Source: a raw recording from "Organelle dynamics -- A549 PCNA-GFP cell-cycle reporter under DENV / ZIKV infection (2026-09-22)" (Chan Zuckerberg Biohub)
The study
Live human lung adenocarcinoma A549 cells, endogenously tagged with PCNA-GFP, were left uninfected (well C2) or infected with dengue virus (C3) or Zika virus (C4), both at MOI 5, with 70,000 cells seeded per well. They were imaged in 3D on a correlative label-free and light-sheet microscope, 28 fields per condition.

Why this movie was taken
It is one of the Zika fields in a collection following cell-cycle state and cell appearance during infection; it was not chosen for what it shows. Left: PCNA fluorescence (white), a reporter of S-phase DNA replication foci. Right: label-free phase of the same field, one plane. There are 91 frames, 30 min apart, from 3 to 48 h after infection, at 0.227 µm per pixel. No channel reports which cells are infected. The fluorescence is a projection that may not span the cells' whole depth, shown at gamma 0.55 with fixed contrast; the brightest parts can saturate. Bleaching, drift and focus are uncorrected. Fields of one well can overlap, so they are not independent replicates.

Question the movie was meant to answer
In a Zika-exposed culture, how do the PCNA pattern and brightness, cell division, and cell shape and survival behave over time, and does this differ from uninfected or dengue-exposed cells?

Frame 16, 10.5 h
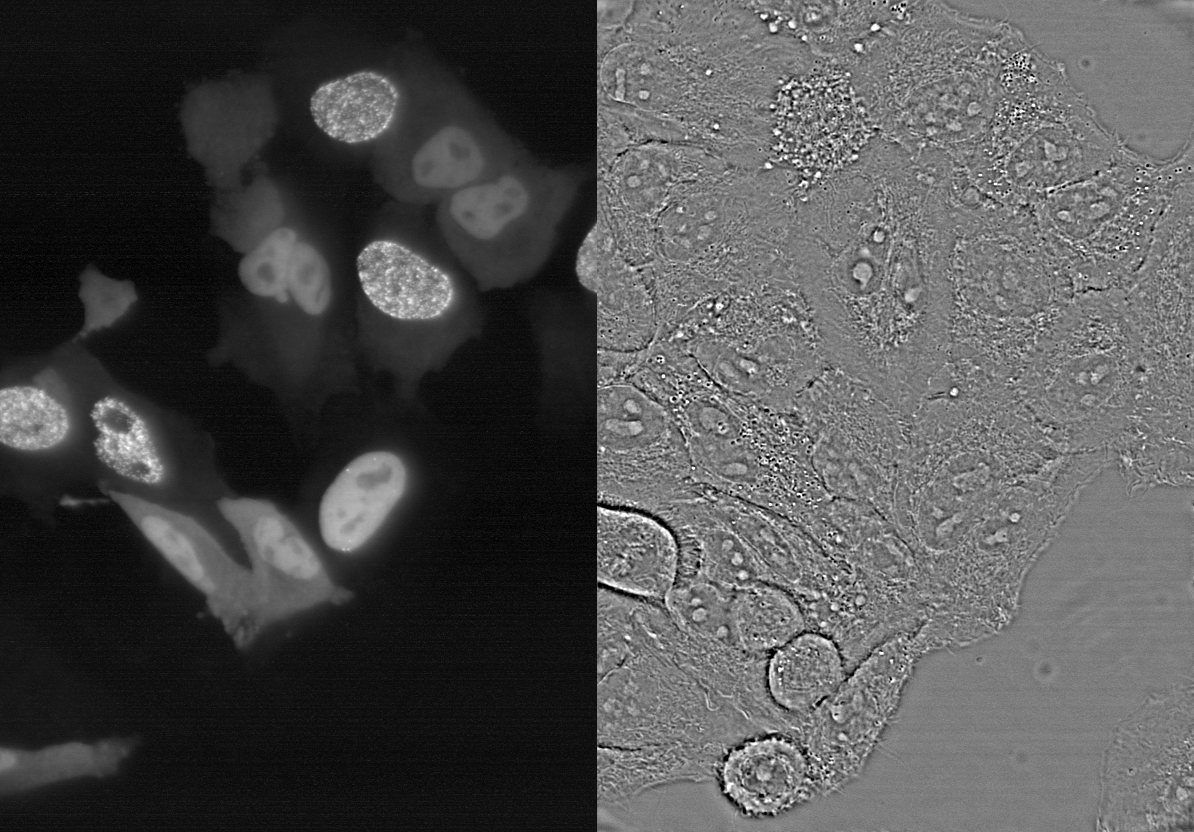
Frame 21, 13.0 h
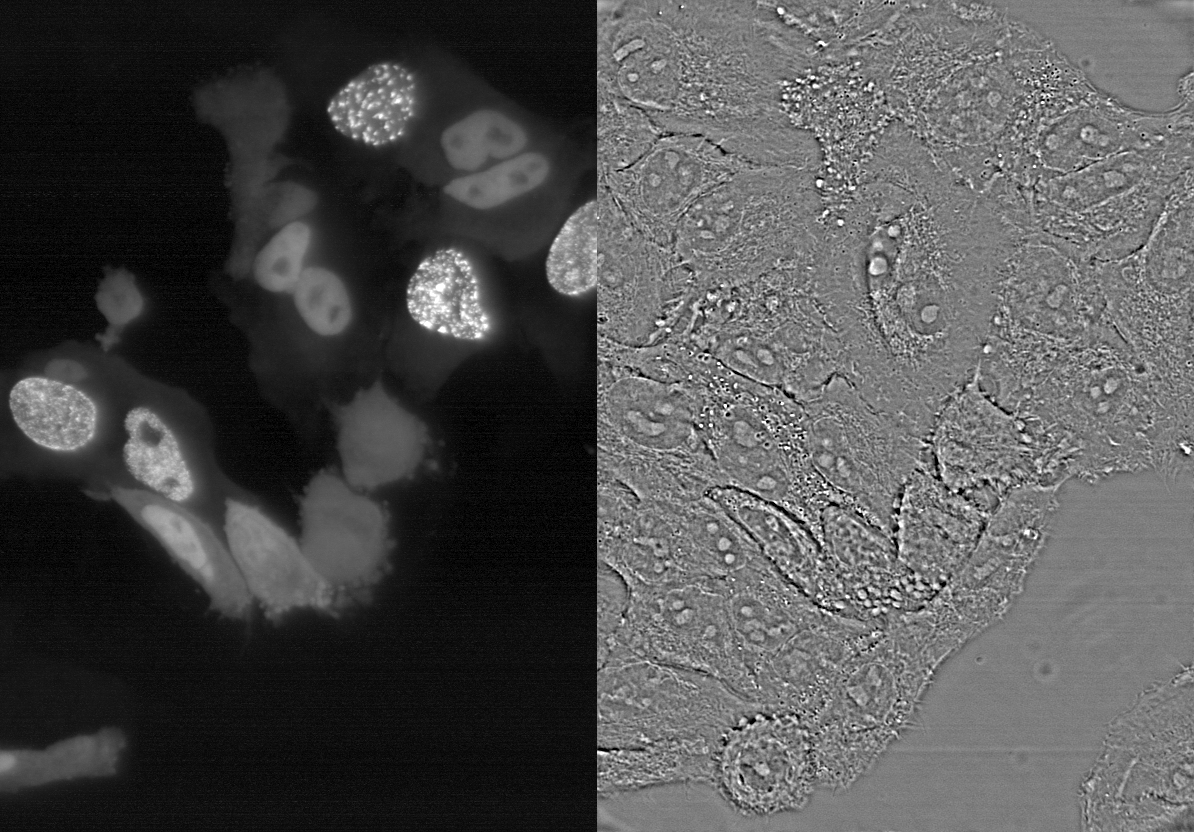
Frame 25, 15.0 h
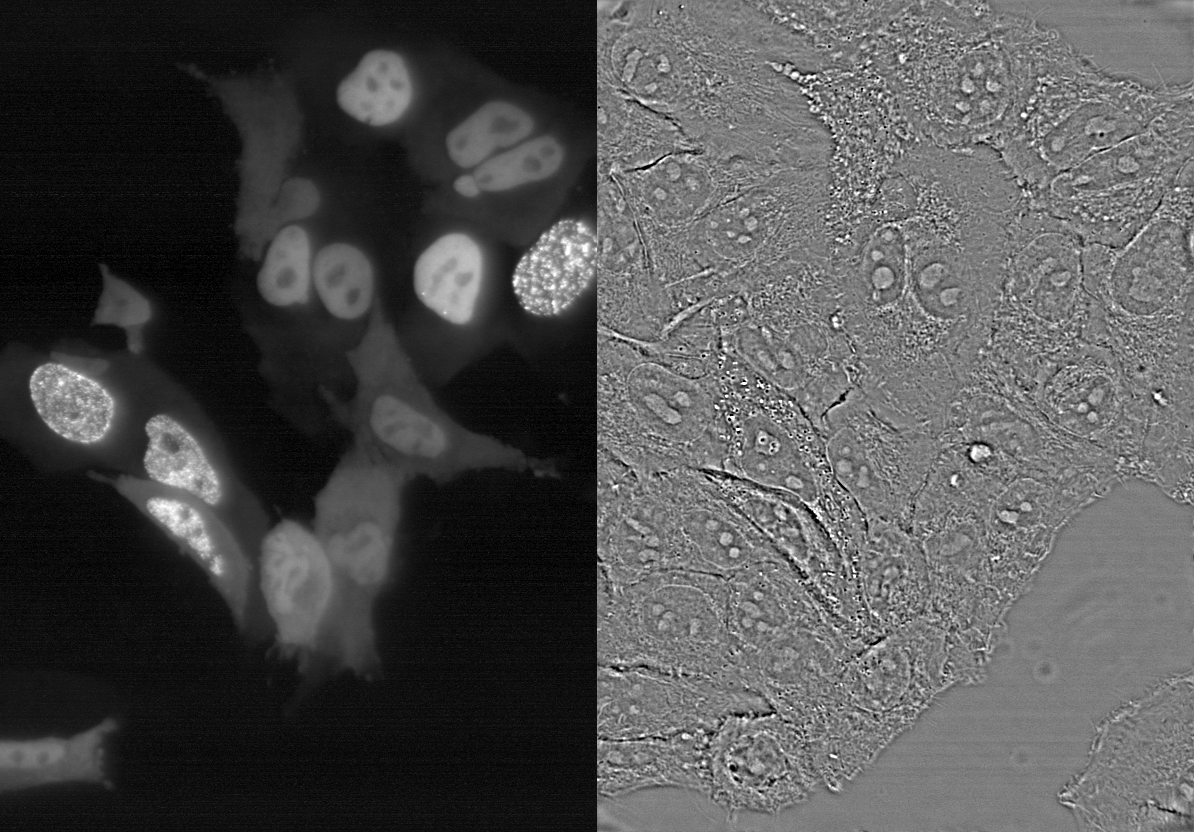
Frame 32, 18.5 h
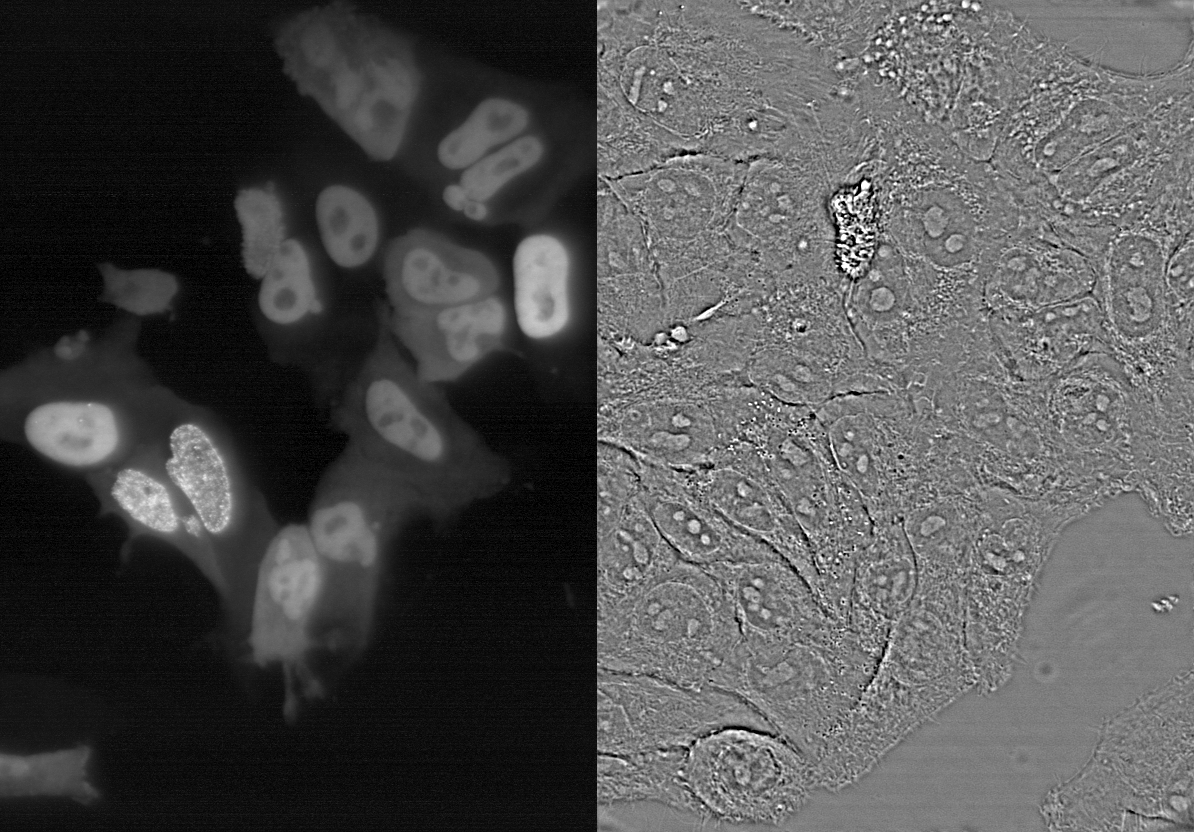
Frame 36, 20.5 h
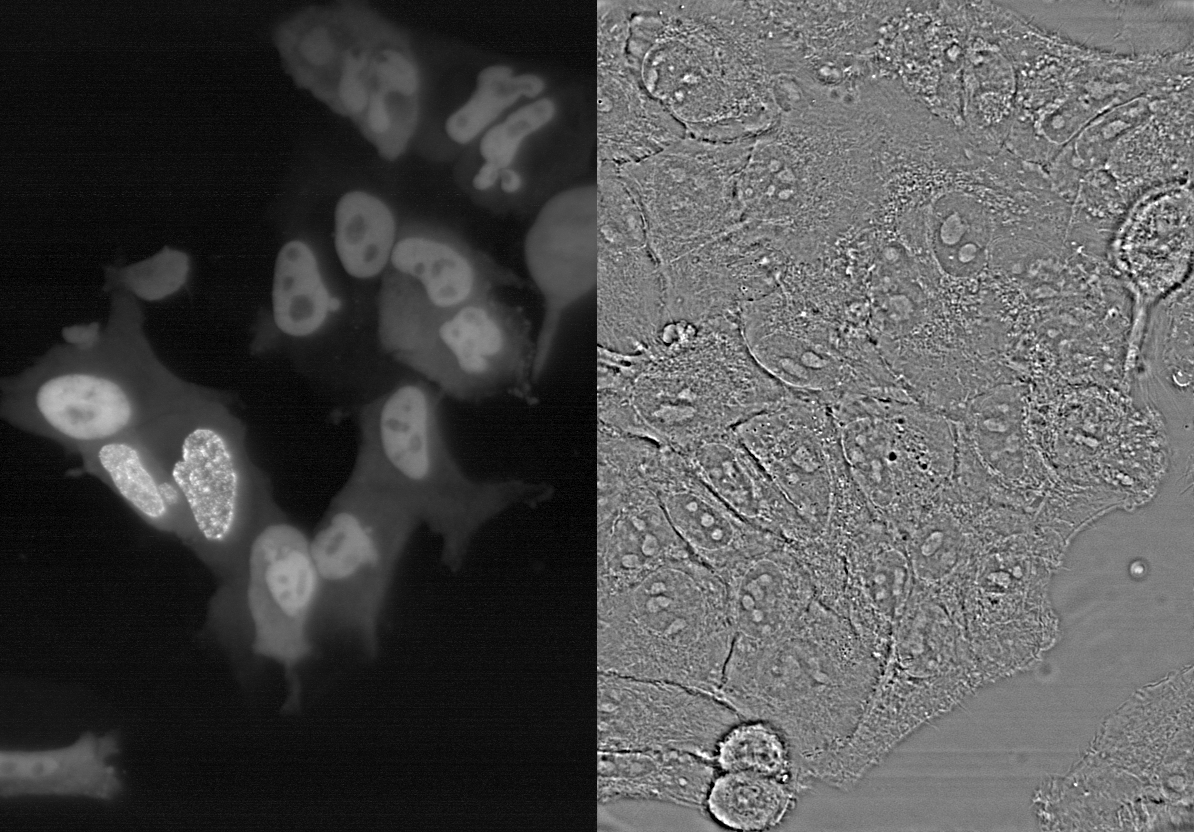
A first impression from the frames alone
Daughters born from 9 h on finish mitosis but are not seen entering S phase again. Seen: the daughters born near 9, 13, 16.5-17, 21.5, 27 and 30 h keep smooth, unspeckled PCNA until they die or the movie ends. Many are watched for 12-29 h. The pair of touching nuclei born near 4 h also never gains foci. A cell born near 5 h entered S after about 8 h. Readable S entries fall at about 5.5, 10 and 13.5 h, and then only at about 22.5 and 28 h. Inference: S phase (13-15.5 h) plus G2 (1-3 h) takes roughly 14-18 h, so divisions ending near 30.5 h would fit a drop in S entry as early as about 13-16 h. The apparently free cycling up to 30 h may then be cells already committed to divide. A G1 or G0 exit would precede the first visible death by many hours. It could come from the virus, interferon or p53 signalling, density, light, or irregular mitosis.

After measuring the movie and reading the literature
Late-born Zika-exposed daughters rarely restart DNA copying
In one Zika-exposed field, 0 of 16 daughter cells born from 9 hours on were seen restarting DNA replication, against 12 of 16 born at 12.5-33 hours in two uninfected fields, but two further Zika fields (3 of 13) did not differ clearly from uninfected, so a virus effect is likely rather than shown.

The limits come first. Whether these cells are infected, and what holds them, cannot be tested here. The main field and the 9 h cut were selected because they showed the effect, and the unselected test, two other Zika fields against mock, is not significant (3 of 13 daughters, p=0.22).

Within the main field the observation is sound. Following PCNA-bright cells through every frame, I found ten divisions. The two daughters born at 5 h entered S after 8.5 and 23 h. Of 16 born from 9 h on, from eight mothers, 0 were seen entering S; 11 were watched for 16 h or more. A foci index measured in four of them stays low with small excursions, while three daughters elsewhere rise at least threefold on entering S. The one late S nucleus in the same field separates less well by index but has plain foci from 28 to 48 h. Projection, gamma and cytoplasmic haze could hide foci in some frames, but are unlikely to hide a whole S phase.

In two uninfected fields, 12 of 16 daughters born at 12.5-33 h entered S, 8 to 20.5 h after birth. Counting all 26 from 9 h on with censoring, the main field differs from mock (p=0.004 by mother, optimistic after selection). Mock also holds arrested cells: two malformed daughters smooth for 25 h and several other cells for 45 h.

Well C4 is not shut down. One daughter born at 9.5 h entered at 18 h, two sisters born near 20 h after about 5 h, and undivided cells at 21.5 and 33 h. The proposed fall in S entry at 13-16 h is therefore not supported. Dengue gave 2 daughters and settles nothing.

The best account, at about 45%, is that Zika exposure lowers a daughter's chance of entering S while committed cells still divide. Faulty mitosis is the main rival (25%): four of eight late main-field divisions gave lobed, multinucleate or micronucleated daughters, although four bipolar-looking daughters also stayed out of S. Chance selection of an extreme field (17%) and a well, crowding or light effect (10%) remain.

The record reports no result. The nearest opened paper shows reduced DNA synthesis, abnormal mitoses and progeny death in Zika-infected progenitors. Others report strain-dependent p53 and p21 induction, multipolar spindles, or no checkpoint activation. A549 cells enter p21-dependent quiescence without virus. Only the daughter-by-daughter timing is new. Blind scoring of all 84 fields, split by nuclear shape at birth, with viral antigen, p21 and p-Rb staining would decide it.

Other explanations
1. Faulty mitosis yields malformed daughters that stop, with or without a Zika role (about 25%). FOR: 4 of 8 late main-field divisions (9, 16.5, 17, 22 h) give lobed, multinucleate or micronucleated daughters; 3 of the 4 mock non-entrants born 12.5-33 h were also malformed. AGAINST: 13 h and 27.5 h main daughters (4 cells) look bipolar yet do not enter; both lobed sisters in C4_0076 entered within about 5 h. Not tested statistically.
2. Selection of an extreme field from ordinary A549 variation: spontaneous quiescence, long G1, few mothers (about 17%). FOR: the field was picked for this; other Zika fields p=0.22; mock G1 runs 8-20.5 h; several mock cells stay smooth for 45 h. AGAINST: 0 of 11 main daughters watched 16 h or more entered.
3. Well, crowding or light (about 10%). Only one well per condition; local density was not measured. Mock cells in tight groups do re-enter.
4. Missed foci from projection, focus or brightness (about 3%). S nuclei are visible at the same times and field, and S phase lasts many frames.
5. Death before entry: contributes (16.5-17 h daughters, three lost after about 12 h) but 11 were watched 16 h or more.

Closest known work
Nearest opened: PMC5180086: Zika in neural progenitors halves Ki-67, lowers thymidine incorporation, and live imaging shows more micronuclei, multipolar mitoses and death of progeny in interphase. Same: less DNA synthesis, bad mitoses, progeny death. Differs: neural cells; birth-to-S time not measured in the passages read. What is left as new: only the daughter-by-daughter timing of S entry in Zika-exposed A549.
PMC5682681 (opened): Zika PRVABC59 raises p53-pSer15 and p21 in neural stem cells, read as arrest; MR766 causes apoptosis. Differs: bulk assays, strain-dependent.
PMC5303270 (opened): Zika and dengue cause extra centriole foci and multipolar spindles in HeLa. Supports rival 1.
PMC9093132 (opened): infected progenitors do not activate G1/S or G2/M damage checkpoints; mitotic catastrophe. Speaks against a checkpoint mechanism, in another cell type.
PMC11876327 (opened): A549 and other p53-wild-type lung cancer cells enter p21-dependent quiescence spontaneously after mitosis; same line and reporter type, no virus. Supports rival 2.
Abstract only: PMC5364389 (mother's S-phase damage, p21, daughter G1 arrest) and PMC10359942 (glucose withdrawal: mothers finish, daughters go quiescent); PMC7349056 (RIG-I in Zika-infected A549), a check.
Ten searches found no daughter-level S-entry measurement in Zika-exposed A549; not exhaustive.

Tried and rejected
- Raw-data handling as the cause. The projection may miss part of the depth, the picture is downsized with gamma 0.55, and cytoplasmic PCNA haze after mitosis dilutes foci, most in the spread 30.5 h daughters. It could hide foci in some frames, but the nuclei show sharp nucleoli, S lasts many frames, and S nuclei remain visible in the same field at 28-48 h. All 91 frames were used, so excerpting is not the cause. A fixed brightness edge near y=370 disturbs one track at about 36-42 h. Unlikely as the explanation, not wholly excluded without stacks.
- A well-wide stop in S entry from 13-16 h: rejected by C4 entries at 18, 21.5, 22.5, 24.5-25, 28 and 33 h.
- Daughters in mock staying out of S equally long: not so for 12 of 16 born 12.5-33 h.
- Dengue as specificity test: 2 daughters, uninformative.
- Not done: blinded scoring, nuclear tracking of all fields, a test stratified by nuclear shape, a density measurement; the call limit is used up.

